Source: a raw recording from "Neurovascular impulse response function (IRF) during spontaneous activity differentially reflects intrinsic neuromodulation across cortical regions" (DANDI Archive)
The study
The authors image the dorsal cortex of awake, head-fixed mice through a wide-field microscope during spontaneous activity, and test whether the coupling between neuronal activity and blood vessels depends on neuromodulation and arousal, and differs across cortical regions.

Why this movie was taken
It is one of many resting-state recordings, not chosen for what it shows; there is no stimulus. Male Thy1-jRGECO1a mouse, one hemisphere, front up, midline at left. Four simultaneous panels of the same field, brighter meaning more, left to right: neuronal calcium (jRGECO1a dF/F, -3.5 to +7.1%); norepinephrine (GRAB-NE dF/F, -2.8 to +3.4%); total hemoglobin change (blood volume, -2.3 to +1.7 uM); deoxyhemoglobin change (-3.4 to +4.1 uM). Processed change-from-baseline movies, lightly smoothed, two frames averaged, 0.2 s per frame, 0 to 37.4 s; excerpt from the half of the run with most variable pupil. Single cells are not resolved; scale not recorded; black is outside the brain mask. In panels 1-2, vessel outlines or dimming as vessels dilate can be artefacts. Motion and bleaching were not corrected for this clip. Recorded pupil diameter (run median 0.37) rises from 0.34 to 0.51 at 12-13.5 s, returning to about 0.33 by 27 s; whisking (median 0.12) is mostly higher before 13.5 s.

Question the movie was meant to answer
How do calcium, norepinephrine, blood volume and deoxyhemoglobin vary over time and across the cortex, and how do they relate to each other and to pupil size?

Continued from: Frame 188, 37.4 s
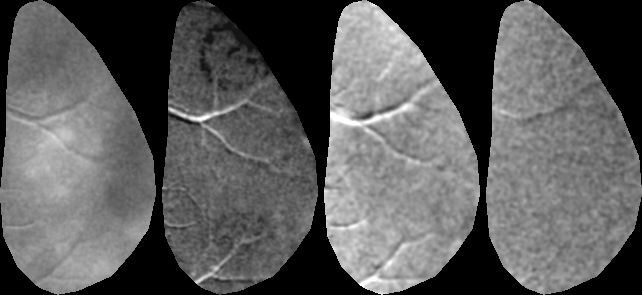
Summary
Pyramidal neurons draw blood locally through neurovascular coupling, while systemic swings move blood across the whole hemisphere and arousal changes over seconds. All three act here. Central bursts occur at 3.6 to 5.2 s, 12.4 to 12.8 s and, weaker, from 37.2 s. Once the hemisphere-wide average is removed, tissue blood volume follows local calcium by about 0.8 s, in excess and in deficit: beside the vein at 5.2 and 10.4 s, laterally at 18.8 s, frontally at 31.4 s, and as a central deficit after the silences at 27.4 and 29.2 s.

On top of this, blood supply cycles everywhere: volume falls, deoxyhemoglobin rises about half a second later, then refill washes it out (2.4 to 3.8 s, 21.4 to 23.8 s, 24.0 to 26.2 s). Neurons are often quiet in the oxygen-poor phases, so reduced inflow, probably from arterial constriction, is likelier than extra demand. Tissue and draining vein change almost together.

Arousal rises once. The pupil widens from about 3 s to a maximum at 12 to 13.5 s; GRAB-NE is most steadily raised from about 11 to 18 s, then declines.

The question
Largely answered descriptively. Calcium is patchy and fast; GRAB-NE and hemoglobin are mostly hemisphere-wide. GRAB-NE averaged over 1.5 s correlates with pupil size (r about 0.8), and more strongly once hemoglobin is accounted for; calcium does so less (0.6), blood volume hardly. With one dilation this is one example, but noradrenergic axons track the pupil in other mice (PMC5105162). Local calcium predicts local blood volume (r about 0.7 in frontal and central cortex) but not the global cycles.

The fast GRAB-NE steps mirror blood volume and occur with or after its fall (2.4, 22.0, 24.6, 34.6 s), so they give no evidence that norepinephrine starts these constrictions. Absorption is the likely cause; similar systems correct for it (PMC11177117), and whether correction here was complete is unknown. An acetylcholine-sensor recording from another mouse lacks the mirroring, so it is not a generic effect of every green sensor. Rhythmic brain displacement, about every two seconds, marks vessel edges but does not go with the tissue steps. Constriction at 15.4 to 16.0 s, after four seconds of raised GRAB-NE, is compatible with norepinephrine, but causation is unresolved.

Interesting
1. Local coupling is steady beneath the global swings. Calcium leads blood volume by 0.8 s in both halves of the clip, and by 1.0 s in all five other recordings examined. Central cortex therefore probably stays depleted because its neurons had been quiet, rather than because its supply differs. High confidence in the delay, moderate in that explanation. Test by silencing central cortex and seeing whether its deficit in each cycle follows.

2. The global cycles are smallest when the pupil is widest (12 to 15 s) and largest at 21 to 27 s. Norepinephrine may steady vascular tone, or drowsier states may free systemic oscillations. Three of four other recordings with pupil data lean the same way, often weakly, and one the opposite, so confidence is low. Test over whole runs with blood pressure and breathing recorded, with and without local adrenergic blockade. The weaker hyperemia after the 12.6 s burst needs no such effect: that burst was shorter and less local.

3. Central and lateral pyramidal activity mostly rise and fall together (r about 0.6), yet at particular moments one fires as the other falls silent (19.8, 29.2, 37.4 s). A shared arousal drive with competing sensorimotor networks or lateral inhibition could produce both. The moments are clear, the mechanism is a guess. Test with tracked behaviour and silencing of one area.

